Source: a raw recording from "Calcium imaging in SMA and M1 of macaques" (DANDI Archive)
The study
The authors express the calcium indicator GCaMP6f, preferentially in projection neurons, in deep layers of the supplementary motor area (SMA) or primary motor cortex (M1) of four rhesus macaques. They image through an implanted gradient-index lens with a head-mounted one-photon miniature microscope, at rest and during arm reaching to touchscreen targets for reward.

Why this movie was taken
It is one of many recordings collected to compare neuronal activity across conditions and to examine synchrony and sequences. Here it is SMA of awake male macaque U, 4 years old, in a reaching session; reach times are not in the file. Left: raw fluorescence, mostly out-of-focus glow. Right: same field, local dF/F with diffuse background removed, from 0 (black) to +2.1% (white), above each pixel's 25th percentile. Active neurons appear as bright spots; fine speckle is noise, and tissue movement can outline vessels or steady spots. The clip runs 0 to 29.8 s (150 frames, about 0.2 s apart), each averaging two raw frames, pixels binned 4x4. The excerpt was placed around one randomly chosen event from the authors' table. Motion and bleaching are uncorrected; spatial scale is not recorded; the view may be rotated or mirrored.

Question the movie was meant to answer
Which SMA neurons, if any, change their calcium signal during this excerpt, when, and with what relation to one another?

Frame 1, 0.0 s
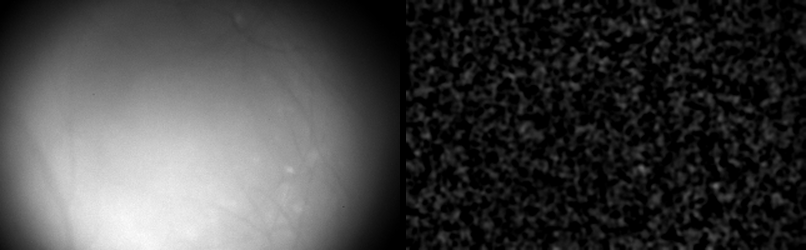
These are projection neurons in the deep layers of the macaque's supplementary motor area, a region that helps prepare and order voluntary movements and sends output to motor cortex, striatum, brainstem and spinal cord. When such a neuron fires, voltage-gated channels admit calcium, which binds GCaMP6f and raises its fluorescence. Pumps and buffers then clear the calcium, so in other preparations a short burst gives a fast rise and a decay over several hundred milliseconds, and sustained firing holds the signal up. The indicator therefore reports firing indirectly, and isolated spikes may go unseen. The excerpt asks which cells become active while the monkey is in a reaching session, and whether they do so together or in order.

At the start the population is near its own baseline, with no neuron showing a clear transient. The dF/F signal is almost all speckle; two slightly brighter spots among the vessels' side of the field could be weakly active cells, but one frame cannot separate them from noise. The raw glow pools fluorescence from out-of-focus cell bodies and neuropil, crossed by blood vessels that absorb light. A few compact bright points beside the vessels are probably well-labelled somata, whose steady brightness reflects indicator content as much as activity.

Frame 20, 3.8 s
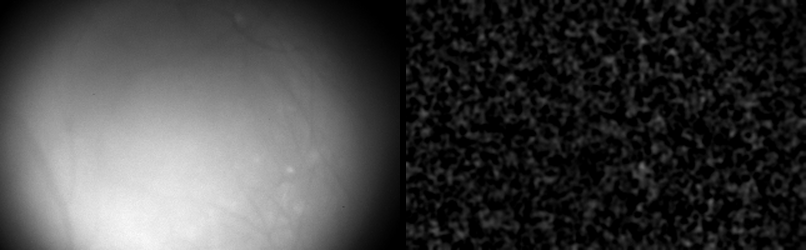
Two neighbouring neurons probably became active one after the other, while the rest of the population stayed near baseline. The first, among the vessels close to the brightest steady soma, shows a compact GCaMP6f rise from 1.8 s, peaks at 2.0 to 2.2 s and is lost in the speckle soon after 2.6 s. That time course fits a brief burst followed by calcium clearance.

A second cell, a little farther from the vessels, emerges at 2.6 s, peaks at 2.8 to 3.0 s at least as brightly as the first, and is still faintly raised at 3.8 s. A comparable peak with a longer tail suggests a burst followed by modest repeated firing. It occupies the site of one of the two faint spots at 0.0 s, so that spot was probably a weakly active neuron rather than noise.

Single-frame spots at 0.8, 2.4 and 3.6 s lie along one blood vessel, where brightness alternates from frame to frame; blood moving past explains them better than firing. The brightest steady soma shows no matching rise and the tissue stays in place. One succession of two cells does not establish a sequence.

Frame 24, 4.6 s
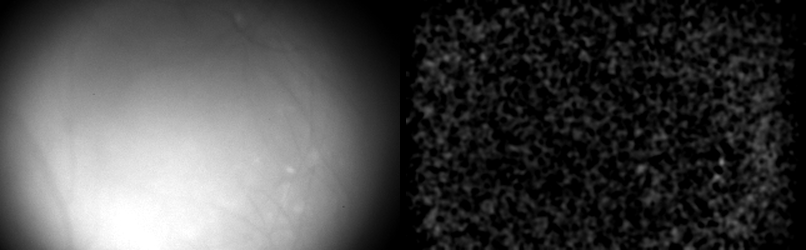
The second neuron stays modestly active, with its faint GCaMP6f signal clearest at 4.0 s and then lingering near the speckle through 4.6 s. This extends its raised period to about two seconds, longer than one brief burst would normally leave, so repeated low-rate firing remains the likelier explanation.

At 4.6 s something different happens across the whole field. Within one frame the pooled glow brightens by about 4 to 5%, over nearly all of the lens view, and a diffuse band lifts around the rim where this broad rise is incompletely removed. Vessels and steady somata keep their positions, so sideways displacement is not the cause. A shared burst of neuropil activity is probable; in mouse striatum, widespread neuropil glow reported collective firing (PMC6338468). A change in blood volume, depth or illumination could do the same.

Two small spots appear with it, one beside a softly bright soma. Both lie on the vessel that has been flickering, so passing blood explains them better than two neurons firing together. The monkey may be moving, though no behaviour is recorded here.

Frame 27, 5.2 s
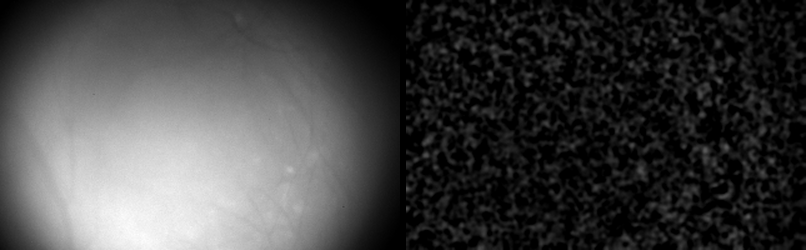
The field-wide brightening of 4.6 s subsides, and no new neuron clearly becomes active. The pooled glow loses about half its extra brightness by 4.8 s and most of it by 5.2 s, and the rim band fades with it. A rise within one frame and a decay over about half a second match GCaMP6f clearing calcium from many out-of-focus processes, so shared neuropil activity remains the likelier cause, although blood volume, depth or illumination could also have changed. The tissue itself does not shift sideways.

The two spots beside the vessels are already lost at 4.8 s. Somatic GCaMP6f transients would usually linger for several hundred milliseconds, and one of the two sites is bright again at 5.0 s, as expected where the contents of a vessel alternate from frame to frame. At 5.2 s a faint crescent curves around a dark gap among the vessels; it lasts one frame and is not a filled, active cell body.

The second neuron's site is faint at 4.8 s, shows a small blob at 5.0 s in the same place as its earlier burst, and is weak again at 5.2 s. It may still be firing at a low rate, but one brighter sample is not a secure new event.

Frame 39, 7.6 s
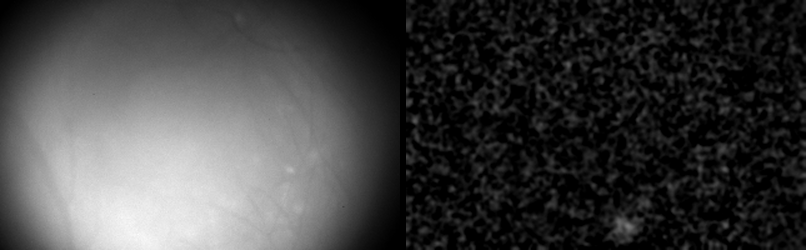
A neuron away from the main vessel cluster, near the lens edge, starts firing at the end of this interval. Its site is at noise level at 6.8 s, shows a broad, faint GCaMP6f rise at 7.2 s and has a brighter, more compact centre at 7.6 s. A signal still building over at least two samples suggests that spikes are adding calcium faster than the cell clears it. The soft halo probably comes from a soma out of focus or from its nearby dendrites. No wider glow accompanies it, so firing is the best explanation.

Two other sources are weakly active before it. A softly labelled, probably out-of-focus soma beside a vessel brightens as a broad patch from about 5.4 to 6.6 s; the small sharp spots on it at 5.6, 6.0 and 6.2 s lie along the flickering vessel and probably come from blood. Then a patch at or very near the site of the first early neuron is raised from 6.2 to 7.4 s, peaking near 6.6 and 7.2 s, so that cell has probably fired again. The three rise one after another with overlap, but one such order shows no coupling.

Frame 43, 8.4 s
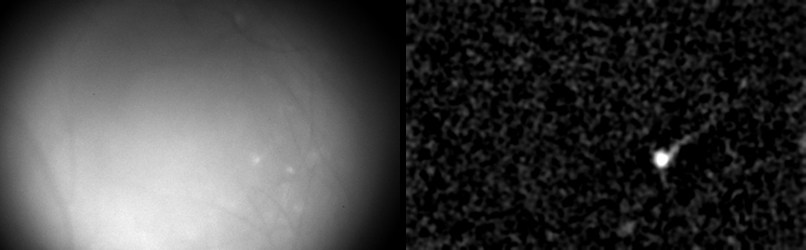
A new neuron, between the edge cell and the vessels, begins a strong burst and becomes the clearest active cell so far. Its site is at noise level at 7.8 s, shows a compact GCaMP6f rise at 8.0 s and keeps brightening to 8.4 s, when the soma also stands out in the raw glow. Such a steep, continuing climb suggests closely spaced spikes loading calcium faster than pumps remove it.

At 8.2 s a stub appears on the soma, and by 8.4 s a long, thin process runs toward the vessels, with a shorter one on another side. These are probably dendrites, the long one perhaps an apical dendrite, where back-propagating spikes open calcium channels. Spikes invade dendrites within milliseconds, so the apparent outgrowth is probably weak signal clearing the noise. A branching, in-focus cell rules out simple tissue shift.

The edge neuron holds until about 8.0 s, then fades, so the two cells overlap briefly, which alone does not show that one drives the other.

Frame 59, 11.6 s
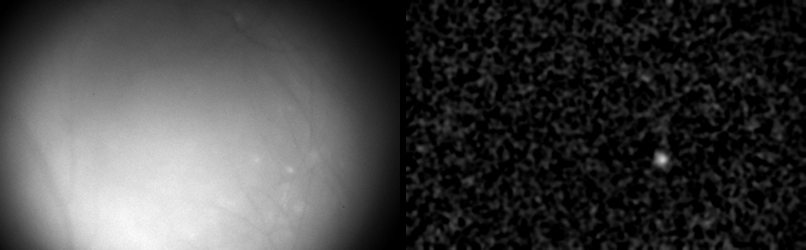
The bursting neuron is now recovering, its calcium falling slowly while the cells around it stay near baseline. Its soma saturates the dF/F display after 8.4 s, but the raw glow shows the peak at 8.6 s and a loss of half the rise by about 10.4 s. Roughly a quarter remains at 11.6 s. A half-decay near two seconds suggests that firing continued at a falling rate after the initial burst, although a large calcium load and slow release from GCaMP6f could also prolong it.

The long dendrite is still filled at 8.6 and 8.8 s, shortens to its base by 9.0 to 9.4 s and is lost by 10.0 s, when only a faint trace of the shorter process remains. Its base falls to about a fifth of its own peak between 9.6 and 10.6 s, while the soma still holds roughly half. The dendrite therefore seems to clear calcium faster, as thin processes with more membrane per volume usually do, and is not merely sinking into noise. The soma fades in place, as expected of calcium clearance. Faint patches elsewhere do not persist, so no other neuron securely joins it.

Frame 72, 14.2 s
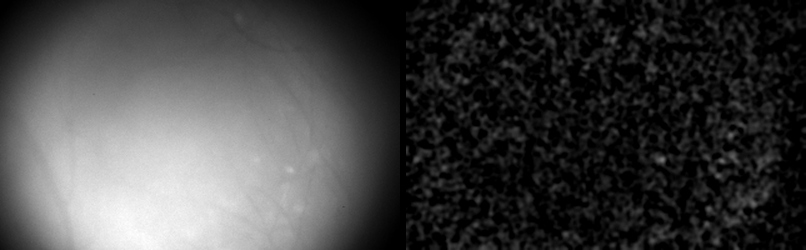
The bursting neuron comes close to its quiet level more than six seconds after its onset at 8.0 s, but has not fully recovered. Its soma is still distinct at 12.4 s, dims through 12.8 and 13.4 s, and keeps a faint remnant at 14.2 s, roughly a tenth of the peak rise, with no clear second burst. This long tail strengthens the case for firing that tapered off rather than stopping after the initial burst, because GCaMP6f usually decays much faster after a brief burst. Strong calcium buffering in a heavily labelled cell could still account for part of it.

No other neuron securely takes over. Small spots at 12.4, 13.4, 13.8 and 14.2 s line up along the same flickering vessel, so they probably reflect blood passing in pulses. The pooled glow also brightens across the field at 12.0 s, by about 3 to 4%, and slightly at 14.2 s, each time with haze toward the lens edge and no sideways shift of the tissue. Shared neuropil activity is a likely cause, with blood volume or depth as alternatives. The large burst therefore ends without a visible single-cell follower.

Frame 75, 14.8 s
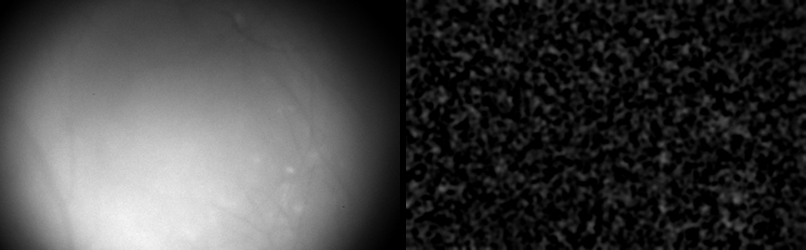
The burst neuron is still finishing its recovery, while the rest of the population stays near baseline. Its compact soma, faintly raised at 14.2 s, brightens slightly at 14.4 s and is weaker at 14.6 and 14.8 s. By eye it nearly merges with the speckle, yet averaged over the soma it still holds about a tenth of its peak rise, so calcium has not fully returned to the quiet level nearly seven seconds after onset. A few late spikes could keep it there, as could slow clearance in a heavily labelled cell; a bump lasting one frame is too small to call a second burst.

Beside the vessels, no soma keeps a signal. A short crescent at 14.4 s, a tiny spot at 14.6 s and a soft patch at 14.8 s each arise in a different place, while the haze toward the lens edge thins. The 14.6 s spot lies on the flickering vessel, and the others last one frame, so moving blood and noise explain them better than cells firing in turn. Still no follower to the burst is visible.

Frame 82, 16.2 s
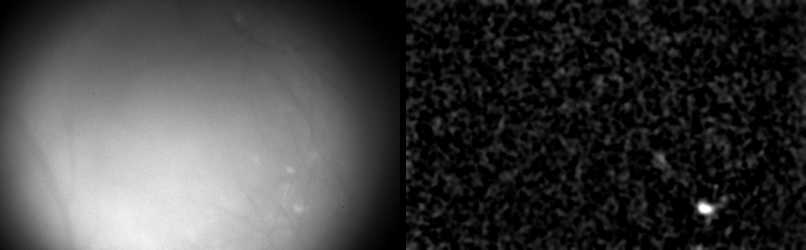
A labelled soma beside the vessels, until now notable only for its steady brightness, starts a strong burst. GCaMP6f rises there at 15.8 s, climbs steeply at 16.0 s and reaches the top of the dF/F range by 16.2 s, when the raw soma has also brightened. A climb over three samples in one place suggests closely spaced spikes. Short processes leave the soma at 16.0 s, probably proximal dendrites carrying spike-driven calcium, and are weaker by 16.2 s although the soma is still brightening.

Just before and during this onset a separate compact bright body travels past the soma. It appears at 15.0 s, bends into a crescent at 15.2 s, stretches at 15.4 s and moves on beyond the soma from 15.6 to 16.2 s, covering a few soma widths in a second along the line of a vessel. It is probably a white cell or plasma gap in the blood, which lets more light through; in nailfold capillaries such cells appear as moving gaps (PMC7763965). A slow calcium wave along a process is less likely. Whether its timing with the burst is more than chance cannot be told.

The first burst neuron is still faintly raised at 15.0 s and elongated at 16.2 s. The two strong bursts start nearly eight seconds apart, so they are not synchronous, but the first tail overlaps the second onset.

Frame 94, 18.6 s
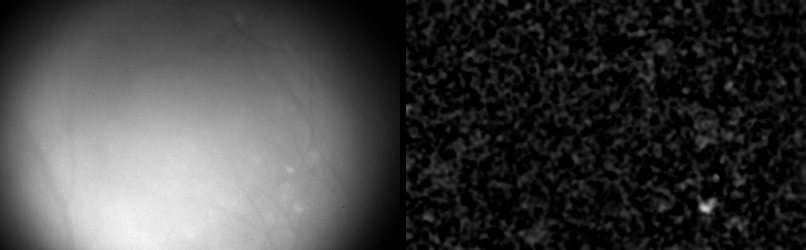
The vessel-side neuron passes from its strong burst into recovery, with calcium entry now falling behind removal. Its soma is still at the top of the dF/F range at 16.6 s, slips below it over the next second and is much dimmer, though clearly raised, by 18.6 s. The raw glow puts its peak between 16.2 and 16.6 s, at about a third of the first burst neuron's rise, so it leaves the display ceiling sooner mainly because it loaded less calcium or lies less sharply in focus. A tail of about two seconds again suggests tapering spikes, or calcium slowly leaving a heavily labelled cell.

A short process, probably a proximal dendrite, is clearest at 16.4 to 16.6 s and fades by 17.8 s, before the soma. At 18.2 and 18.6 s a lobe appears on the soma's other side. It could be renewed dendritic calcium, but it lies toward the vessel, where passing blood is as likely. A tiny spot beyond it recurs on the vessel itself.

The first burst neuron sinks from its faint signal toward baseline over the first second here. No other neuron securely joins.

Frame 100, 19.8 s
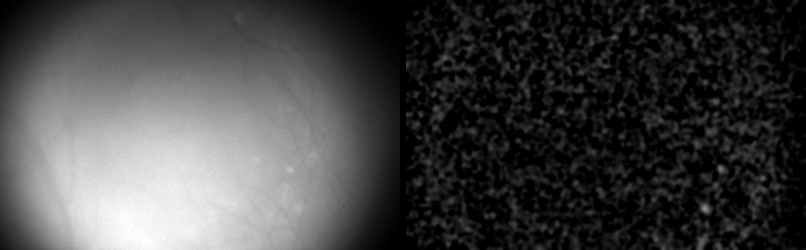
The vessel-side neuron fires a little longer and then slows. Its soma brightens from 18.6 s to a small second peak near 19.2 s, then dims quickly and has lost about half of that by 19.8 s, four seconds after onset, though it stays clearly above its quiet level. A renewed rise followed by a fall over some 0.6 s fits late spikes topping up calcium until clearance takes over. This favours tapering, uneven firing over slow calcium release alone as the cause of the long tail.

The lobe seen at 18.6 s weakens and is gone by 19.2 s, while a short stub on another side shows best at 19.0 and 19.4 s, where the soma's process was seen during the burst. It is probably a proximal dendrite, although it runs beside a vessel and passing blood could contribute.

Nearby, a tiny spot flickers at 19.4 and 19.8 s, not quite where it was at 18.6 s. By 19.8 s it lies on the flickering vessel, so blood explains it better than a follower. The pooled glow also rises by 2 to 3% across the field at 19.8 s, with no sideways shift of the tissue.

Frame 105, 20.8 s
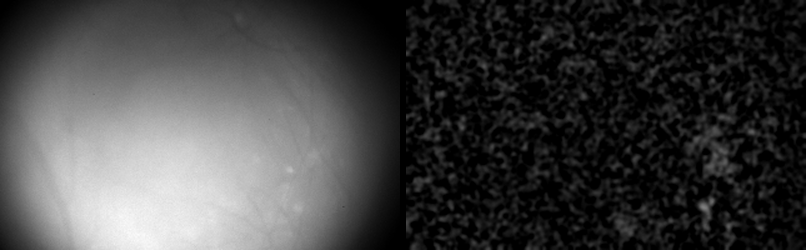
The vessel-side neuron is probably still firing at a low rate. Its soma brightens modestly through 20.2 to 20.6 s, where calcium clearance alone should have kept dimming it, and the rise stays small beside the burst at 16 s. By 20.8 s the soma is dimmer and stretched, with short extensions at either end. These could be proximal dendrites, though blood passing in the adjacent vessel could also shape them.

A broader, weaker signal also emerges deeper among the vessels: a diffuse haze is faint at 20.2 and 20.4 s and clearer at 20.6 and 20.8 s. It surrounds the softly labelled soma that was weakly active near 6 s, so this out-of-focus cell or its neuropil is probably active again. Its texture changes from frame to frame because it is overlaid by the flickering vessel.

The neuron near the lens edge, active from 7.2 s, also shows a faint patch at 20.8 s in its old place, perhaps a few spikes. The haze, the edge cell and the vessel-side soma's late activity overlap in time. Each is weak and they rise differently, so this is coactivity, not secure synchrony.

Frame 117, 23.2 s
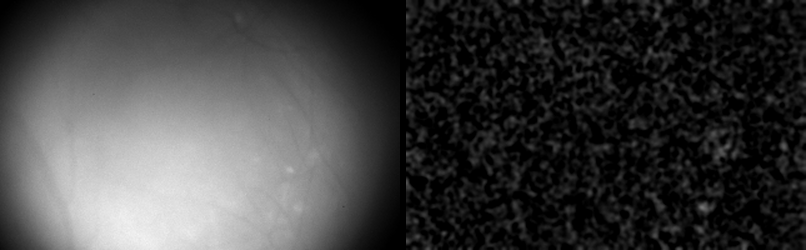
A blurred source deeper among the vessels becomes the more active one, probably a neuron lying out of focus. Its haze is loose at 20.8 and 21.2 s, gains a brighter centre at 21.6 s and gathers into a compact patch at 22.0 s, over the softly labelled soma that also brightened near 6 s. It weakens after 22.4 s but lingers to 23.2 s. A gradual rise and fall lasting over two seconds suggests modest repeated firing, not a burst like the earlier two. The tightening, and the return of signal to the same labelled site, favour a single cell over diffuse neuropil, although the vessel crossing it still adds flicker.

The vessel-side neuron is near the end of its activity. It splits into two small spots at 21.2 s, the outer one toward the vessel, is faint at 21.6 s and returns weakly at 22.2 and 23.0 to 23.2 s. It stays slightly above its level before the burst, so sparse spikes may continue. The blurred source peaks while this soma only flickers, so the two signals overlap without a shared peak.

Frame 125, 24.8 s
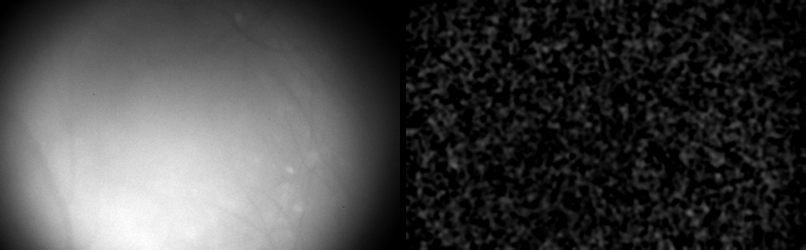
The second early neuron, a little way from the vessels and first active near 3 s, fires another brief burst while the two recent sources fade. Its site is at noise level at 23.4 s, rises at 23.6 s, peaks as a compact GCaMP6f signal at 23.8 s, then weakens through 24.0 and 24.4 s and is close to the speckle by 24.6 to 24.8 s. The peak falls on the same spot as at 2.8 s, so this is very probably the same cell. A quick rise and a decay within about a second fit a few closely spaced spikes followed by calcium clearance, without the sustained firing of the two strong bursts. A faint tail at 24.2 s could be a proximal dendrite or noise.

The blurred source stretches into a thin line at 23.4 s and fades after 23.6 s. That line suggests that the vessel crossing the cell shaped its late haze. The vessel-side soma only flickers, so the new burst follows these signals without secure synchrony, and the population ends near baseline.

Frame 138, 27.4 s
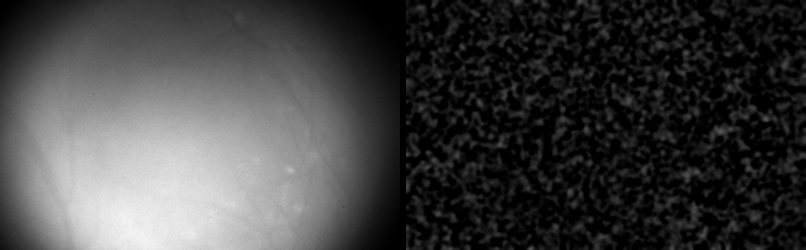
The first strongly bursting neuron fires briefly again in these two and a half seconds, against an otherwise quiet population. Its soma begins to brighten at 25.8 s, is a compact GCaMP6f spot at 26.0 and 26.2 s and fades from 26.4 s, with a faint remainder after that. The rise is under a fifth of its burst at 8 s, so a few spikes are enough, and it falls exactly on the same soma. It comes about two seconds after the second early neuron's burst at 23.8 s, too long and too isolated to read as one driving the other.

No other cell produces a secure transient. The vessel-side soma flickers once more near 25.6 s, slightly above the speckle. A second spot at 26.0 s lies on the flickering vessel, and a faint patch among the vessels at 27.4 s does not last, so moving blood and noise explain them. Sparse single spikes could still occur below the noise; even in two-photon population imaging most go undetected (PMC8060029), so quiet sites are not proven silent.

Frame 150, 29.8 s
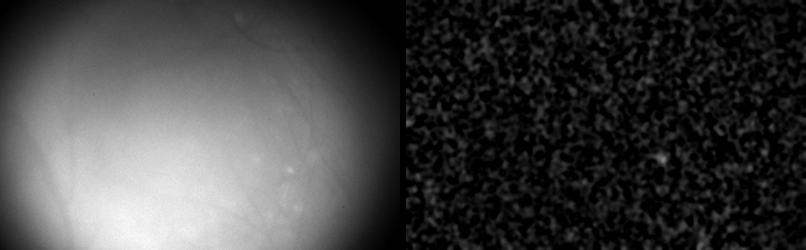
The first strongly bursting neuron reactivates and is still raised when the excerpt ends. Its site is near noise level through 28.4 s, shows a compact GCaMP6f spot at 28.6 s, peaks at 28.8 s at about a third of its rise at 8 s, drops by 29.0 s and then holds a lower level through 29.8 s. A sharp peak followed by a plateau suggests a short burst and then modest repeated firing, well below its first event. The signal sits exactly on the earlier soma, beside a brighter steady soma that shows no matching rise.

A weaker patch next to it appears first, at 28.2 s, becomes a short arc by 28.4 to 28.6 s and is faint afterward. It lies at the second early neuron's site, so that cell probably fires weakly again, slightly ahead of its neighbour. Haze near the lens edge at 29.4 s does not last.

Across the excerpt, then, a few neurons are active repeatedly, mostly at separate times with some overlap, and their order and intervals vary. I see no secure synchrony or repeated sequence, and without reach times I cannot link any of them to movement.

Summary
Deep-layer SMA projection neurons admit calcium when they spike, and GCaMP6f reports its build-up and slower clearance. Here most labelled cells stay near baseline while about six sources become active, several of them more than once. Two neighbours fire weakly from 1.8 and 2.6 s. A softly labelled blurred soma and the first neighbour are raised between 5.4 and 7.4 s, and a neuron near the lens edge rises from 7.2 s. A further neuron bursts strongly from 8.0 s, its processes visible by 8.2 to 8.4 s, peaks at 8.6 s and keeps a tail to about 16 to 17 s. A vessel-side soma bursts from 15.8 s and tapers past 20 s, probably with low-rate firing. The blurred soma is active again from 20.2 s, peaking near 22 s. The second neighbour fires at 23.6 to 23.8 s and probably at 28.2 s. The first burst neuron fires again at 25.8 to 26.2 s and at 28.6 s, remaining active at 29.8 s. The pooled glow brightens briefly across the field at 4.6, 12.0, 19.8 and 29.0 s without sideways tissue shift, probably shared neuropil activity. Blood moving in one vessel makes many small flickering spots.

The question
The movie answers this partly. The clearest changes are the strong bursts starting at 8.0 and 15.8 s, in different neurons, and the first burst neuron's later events at 26 and 28.6 s. The early pair, the edge neuron (7.2 to about 8.4 s) and the second neighbour's return at 23.8 s are weaker but convincing. The blurred soma (near 6 and 20.2 to 23.2 s), the edge cell's faint return at 20.8 s and the patch at 28.2 s are less certain. Signals overlap: the edge neuron with the first burst's onset, that burst's tail with the second burst's onset, and the blurred soma with the vessel-side tail. None shares a peak, and no pair of traces is strongly correlated. The second neighbour precedes the first burst neuron twice late in the clip, but by about two seconds and then by 0.4 s, so I see no secure synchrony and no repeated sequence. Undetected single spikes, overlap with blood flow and missing reach times limit the answer.

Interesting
1. The first burst fills a long process by 8.4 s, and its base drops to about a fifth of its peak near 10 s while the soma holds about half. This could mean back-propagating spikes with faster dendritic clearance. I am fairly sure it is a dendrite and moderately sure of the faster decay. Full-rate traces from soma and process, or two-photon imaging, would test this.

2. Both strong bursts leave tails lasting seconds, suggesting tapering or persistent firing, perhaps during preparation or holding. I am moderately sure of prolonged firing and unsure of its role. Simultaneous electrophysiology would separate spikes from indicator buffering, and aligning to reach times would test the role.

3. One vessel carries bright spots that alternate about 2.2 times a second, and a compact body travels along it from 15.0 to 16.2 s, passing the vessel-side soma as its burst begins. This is probably pulsing blood with white-cell or plasma gaps, since white cells appear as moving gaps in nailfold capillaries (PMC7763965). I am fairly sure of the flow, though the 5 Hz sampling may alias its rate, and unsure whether the coincidence with the burst matters. Full-rate imaging with a plasma dye would test both.

4. The glow's brief field-wide rises could reflect collective input or firing, as neuropil glow does in mouse striatum (PMC6338468). Confidence is low, because blood volume, depth or illumination could also change it. Aligning them to reaches and to a calcium-independent excitation channel would separate these.

